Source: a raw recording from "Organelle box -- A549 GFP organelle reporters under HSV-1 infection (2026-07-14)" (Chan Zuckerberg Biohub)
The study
Live A549 human lung adenocarcinoma cells, each well carrying one GFP-tagged organelle marker, are left uninfected or infected with mCherry-tagged herpes simplex virus 1 (HSV-1) and imaged every 3 h on a spinning-disk confocal.

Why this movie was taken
It is one of 32 infected fields (wells C6, D6) filmed with this marker, alongside 17 uninfected fields (wells A6, B6), to pair an organelle reporter with infection, nuclear and label-free signals. Well D6, MOI 3. Top left: GFP-tagged ATP1B3, a plasma membrane marker (maximum projection, which may not span the whole cell depth). Top right: label-free phase, one plane. Bottom left: viral mCherry, which reports infected cells, one plane. Bottom right: Hoechst (DNA), one plane. Six frames, at 0, 3, 6, 9, 12 and 15 h after virus was added; 0.351 µm per pixel. Cells can move, divide or detach unseen between frames. Fluorescence is shown with gamma 0.7 and fixed contrast, and the brightest parts can saturate. Bleaching, drift and focus are not corrected. The field was not chosen for what it shows and may be uneventful.

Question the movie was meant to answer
Do the ATP1B3 signal, cell shape, nuclei and viral mCherry change over 15 h after HSV-1 is added, and if so when and in which cells?

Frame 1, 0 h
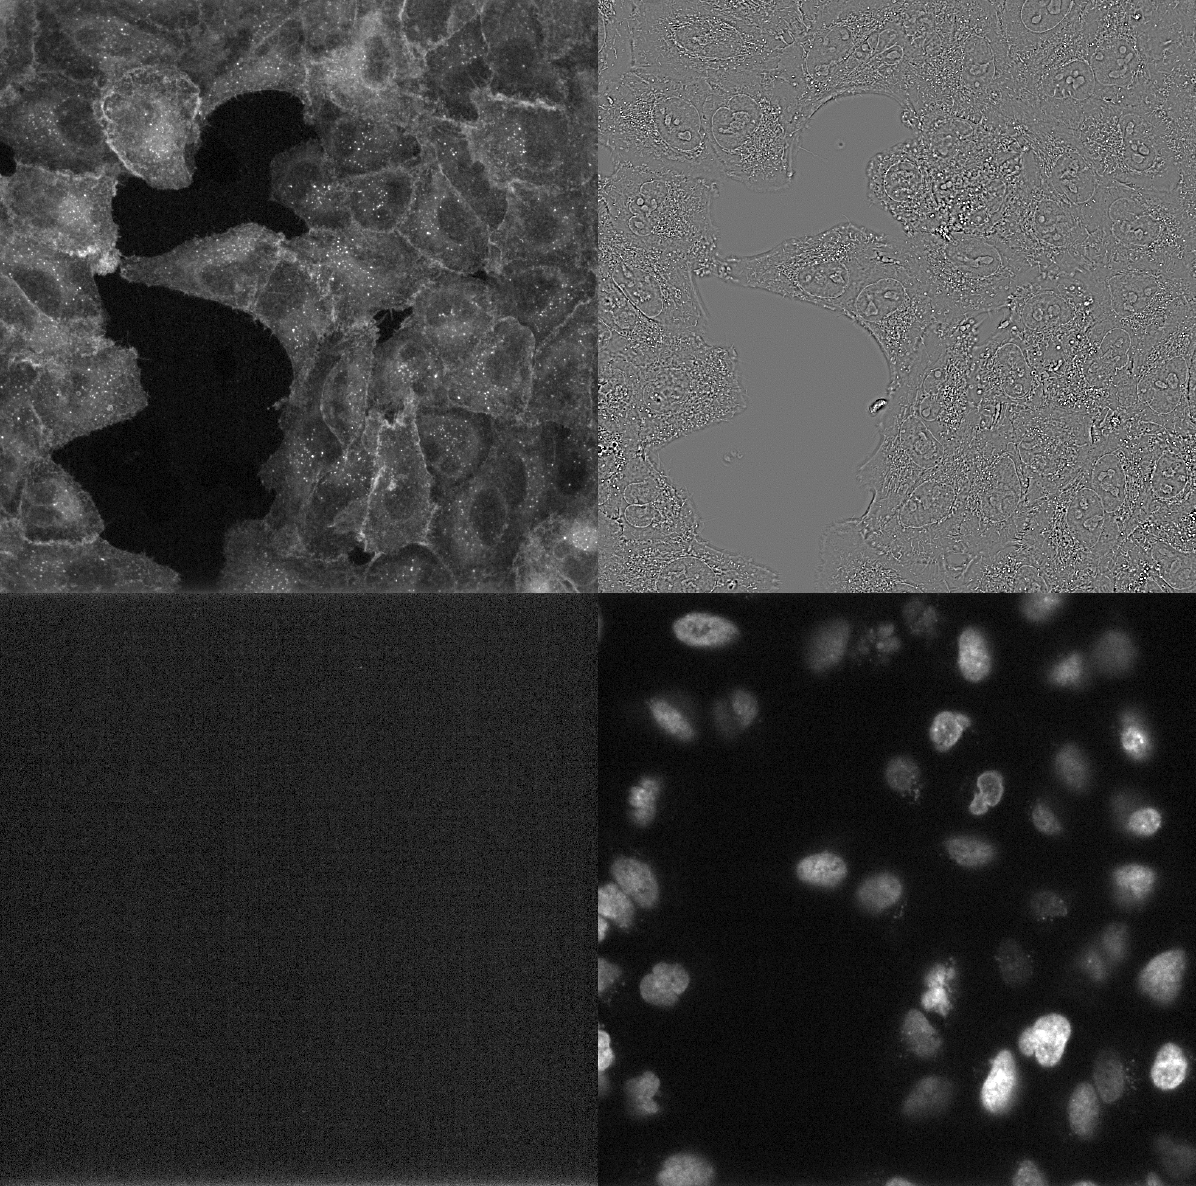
These A549 cells form a spread epithelial sheet whose plasma membranes carry GFP-tagged ATP1B3, the β3 subunit of the Na⁺/K⁺-ATPase. The β subunit helps the catalytic α subunit fold and reach the surface, where the pump exports sodium and imports potassium, sustaining the ion gradients that set membrane potential and cell volume. From other work, HSV-1 fuses with host membranes, sends its capsid along microtubules to the nucleus, and there transcribes and replicates its DNA, later remodelling the nucleus, cytoskeleton and membrane traffic. The experiment asks when each cell begins making viral mCherry, and whether its pump-bearing membrane, shape and nucleus then change.

At 0 h no cell shows mCherry above background, as expected before viral gene expression; this does not rule out bound or entering virus. The cells are flat and joined around an open gap, with one tapered cell reaching across it. ATP1B3 outlines cell contacts and ruffled free edges, while scattered puncta are probably endosomes or secretory carriers. Most nuclei are oval, with clear nucleoli in phase. A few are already lobed, indented or fragmented, and one cell cluster by the gap is coarsely granular, so these features predate any visible infection and set the baseline.

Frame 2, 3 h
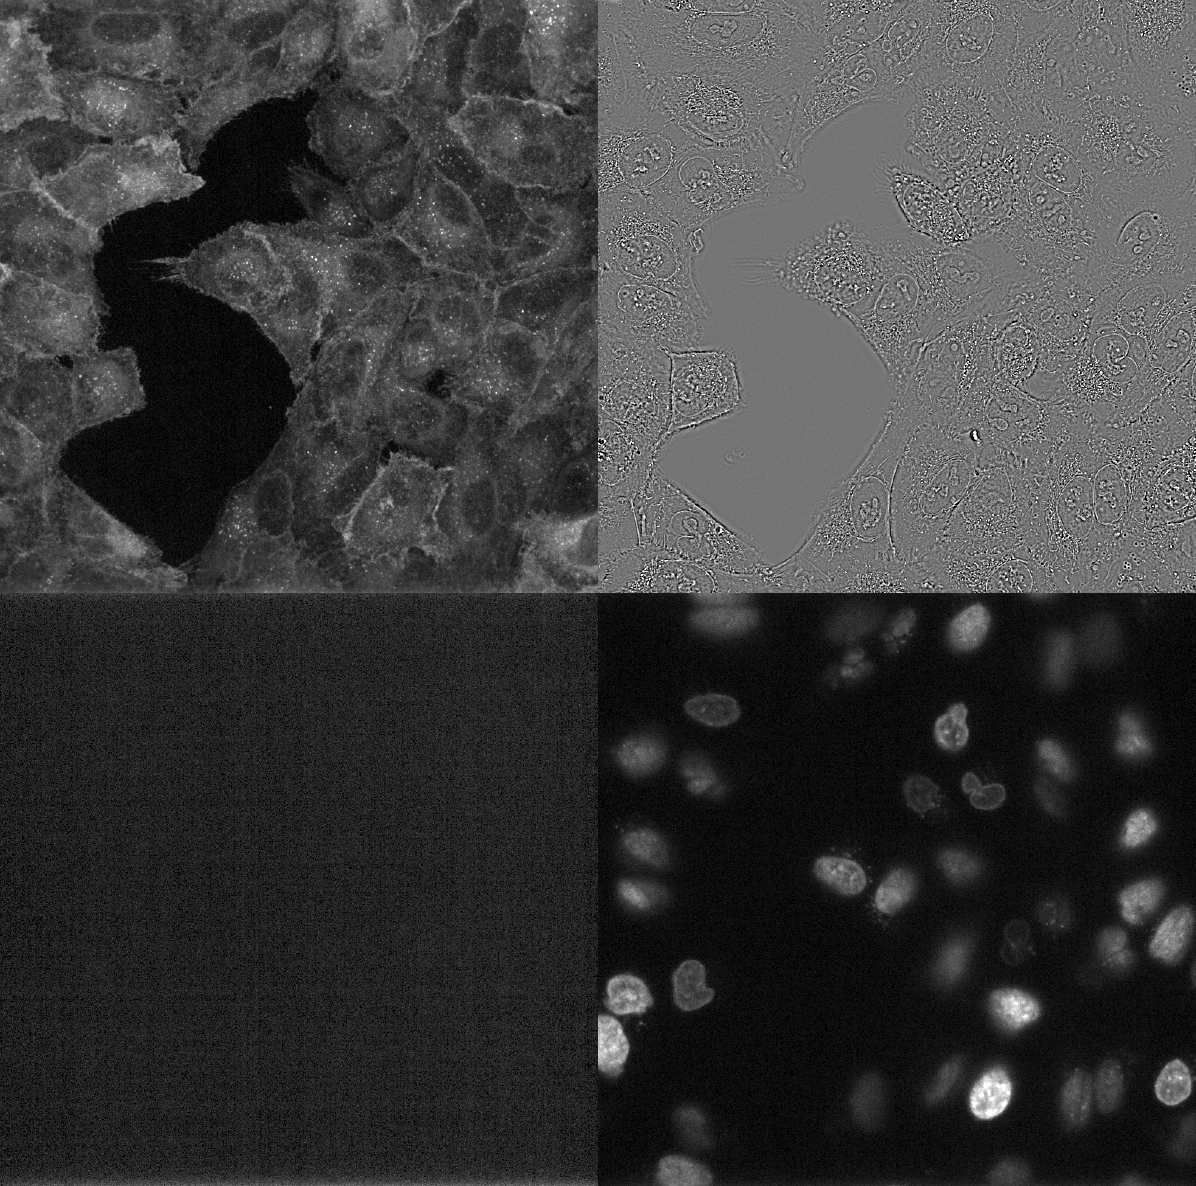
The cells are still in the silent part of infection, or not yet infected: at 3 h none shows mCherry above background. From other work, the immediate-early protein ICP4 already forms nuclear foci by 2 h (PMC6832731), so the reporter may lag behind viral entry.

What changed is mostly motility. The tapered cell has pulled back its tip, leaving thin ATP1B3-positive fibres over the gap, probably retraction fibres still anchored by adhesions. Its body is now shorter and more granular in phase. At the gap's lower end, cells have spread together and closed the opening, so the sheet remains adhesive and active. ATP1B3 still marks contacts, free edges and puncta; it has dimmed by only about a tenth, as it does in uninfected fields.

Several nuclei, including an indented one beside the gap, now show a dimmer interior with a sharper Hoechst rim. This could be early chromatin margination, but the bilobed nucleus already had a rim at 0 h, uninfected fields also contain an occasional indented, rimmed nucleus at 3 h, and the typical nucleus here is no more hollow than in those fields. The rims cannot yet be assigned to the virus.

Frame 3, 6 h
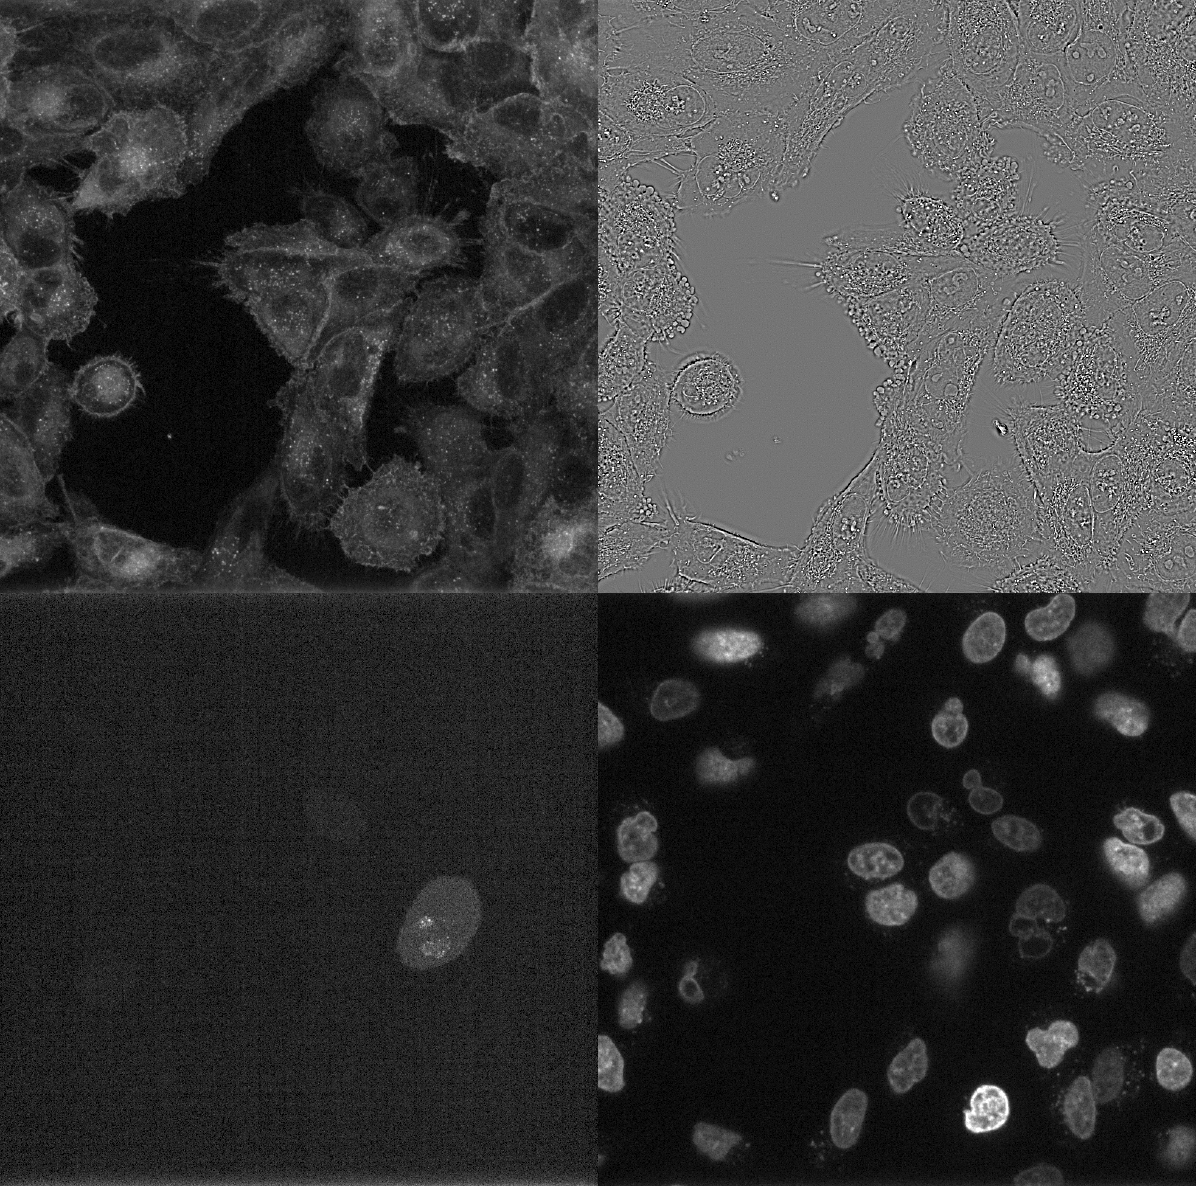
Infection has become visible in one cell on the right side of the gap. Its mCherry fills the cell and forms clusters over the two smaller lobes of its nucleus. These lobes are nearly empty of Hoechst inside, with DNA at the rim, as expected if viral replication compartments are pushing chromatin outward; without knowing which viral protein is tagged, that is a guess. A dim, rimmed nucleus was already present there at 3 h, which would fit early margination. Two other rim-nucleus cells show mCherry barely above background.

One of these, the angular cell at the gap, has rounded up, and its indented nucleus now appears as a small ring. More widely, the sheet is contracting: mCherry-negative cells also become granular, bulge with rows of round blebs along free edges, bear retraction fibres and leave new gaps. Uninfected sheets do the opposite over these hours, staying smooth and closing their gaps, so this goes with the infected wells; the cells may be infected before the reporter shows, or reacting to the inoculum or to infected neighbours.

Nuclei across the sheet are also sharper and more rimmed than in uninfected fields, although contraction may have brought some into the focal plane. ATP1B3 in the positive cell is about as bright as in the rest of the sheet. Across the sheet it has fallen to roughly 60% of its starting level, against 70–80% in uninfected fields.

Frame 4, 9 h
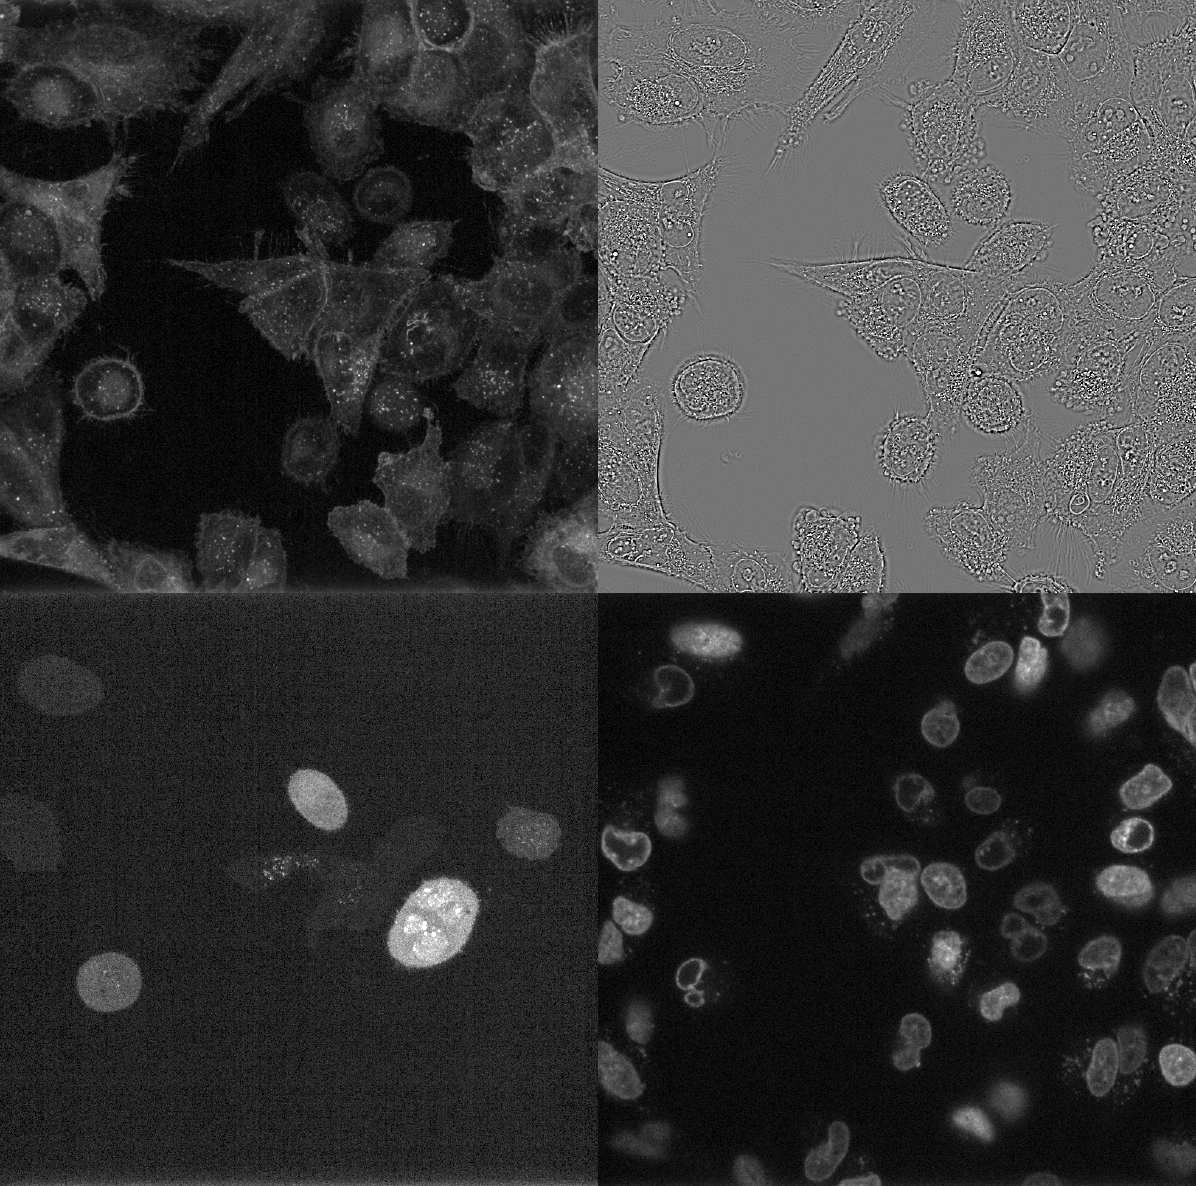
Viral gene expression is spreading, still out of step between cells. The first positive cell is far brighter, with clusters now over all its nuclear lobes, and the two faint at 6 h, the rounded cell in the gap and an oval one near its centre, are now clearly positive. Dimmer mCherry has appeared elsewhere, including along the left side of the sheet. In the tapered cell it forms clusters over a nucleus with emptied compartments. This cell, its central neighbour and a third cell beyond share the same faint diffuse level, although an ATP1B3-marked contact still separates the first two.

Most positive cells have hollow, Hoechst-rimmed nuclei, most mCherry-negative ones do not, and two on the left were less hollow at 6 h. Uninfected nuclei stay filled. This supports chromatin displacement by probable viral replication compartments over a focus effect.

ATP1B3 still marks cell edges, but puncta are more prominent in many cells, and bright curved clusters sit by the first cell's nucleus, perhaps from altered trafficking. mCherry-negative cells share the puncta, and some have rounded; uninfected fields show neither change as a widespread shift.

Contraction is not uniform: left-hand cells have spread again and the tapered cell has extended. Below, two smaller cells replace one with condensed chromatin, probably after division.

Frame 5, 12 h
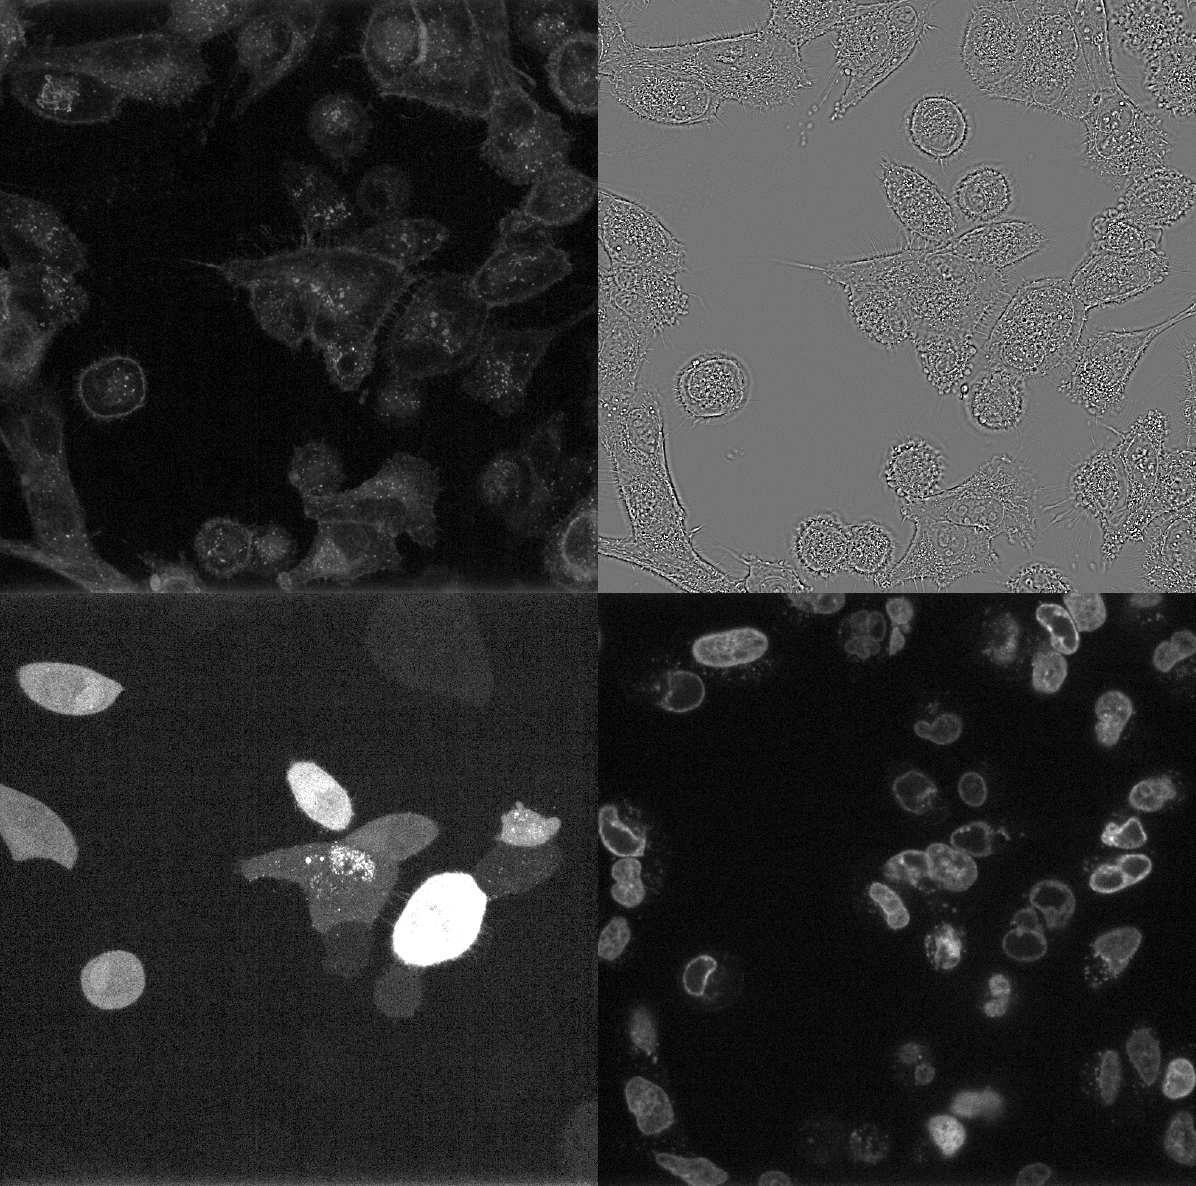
Infection is still spreading out of step. The first positive cell now saturates the mCherry display, the oval cell nearly does, and the upper-left cell has brightened strongly. A right-hand neighbour has become positive as its previously filled nucleus hollowed into two Hoechst-rimmed compartments, again pairing viral expression with chromatin displacement. In the upper-left and gap rounded cells, diffuse mCherry is somewhat stronger over the nucleus.

The tapered cell and its central neighbour may have fused: the ATP1B3 line between them has faded, their mCherry has risen in step, and their nuclei lie closer together, with bright mCherry clusters now over the neighbour's still DNA-filled nucleus. A small cell tucked against both keeps its ATP1B3 contact and stays mCherry-negative, so that boundary holds. Even mCherry alone is weak evidence, because an upper pair is also even across a bright ATP1B3 contact. HSV-1 glycoproteins can drive fusion, though clinical isolates rarely form syncytia (PMC13556964); overlap or junction loss could look similar.

ATP1B3 still outlines the rounded cell. In the upper-left cell it gathers beside the nucleus where mCherry is weaker, probably a membrane-rich compartment; the first cell's curved clusters have become scattered spots. Cells now carry about a third of their starting ATP1B3 signal, while uninfected cells keep about 70%, so bleaching alone does not explain the dimmer edges.

The right-hand sheet has opened further. Several mCherry-negative cells have rounded too, so rounding alone does not identify reporter expression.

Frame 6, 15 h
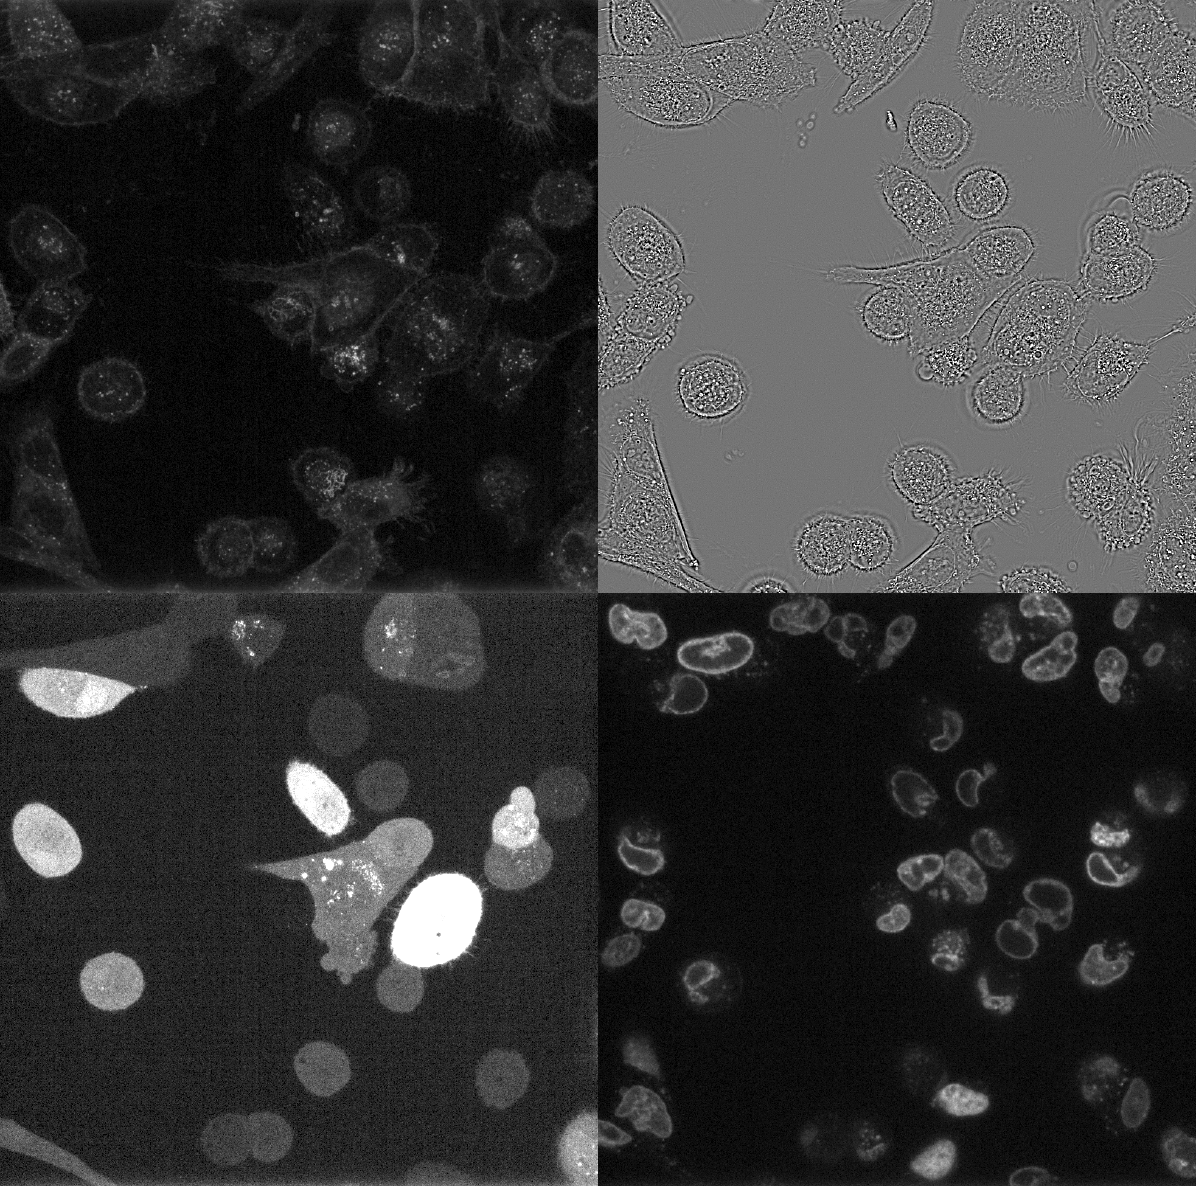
Infection has become widespread, though still out of step. Several round cells that lacked clear mCherry at 12 h now carry it dimly, including two above the tapered cell and a pair near the bottom of the field. In these cells rounding came before detectable reporter, so reporter-negative round cells may already be infected.

The spread upper-left cell turned on mCherry as its filled nucleus became a Hoechst rim around a central clump, again linking expression with chromatin displacement. Some spread cells with filled nuclei remain negative.

The tapered cell and its central neighbour still match closely in mCherry, and a lower cell that was half as bright at 12 h has nearly caught up, strengthening the case for fusion. A third partner is less certain: it is about a third brighter and keeps an ATP1B3 edge and a phase contour. The small cell tucked against them has rounded and stays nearly negative. An upper pair that was even at 12 h now shows a sharp mCherry step along its ATP1B3-marked contact, so separate cells can match by chance for a time.

ATP1B3 edges are fainter and puncta cluster centrally in many cells. Signal per cell area is near a quarter of its starting level, against 65–80% in uninfected fields, so the loss goes with infection rather than bleaching; rounding out of the imaged depth and altered trafficking are both plausible. Bright cells retain mCherry, arguing against widespread lysis, but one shrunken, blebbing right-hand cell has ragged, condensed DNA and may be dying.

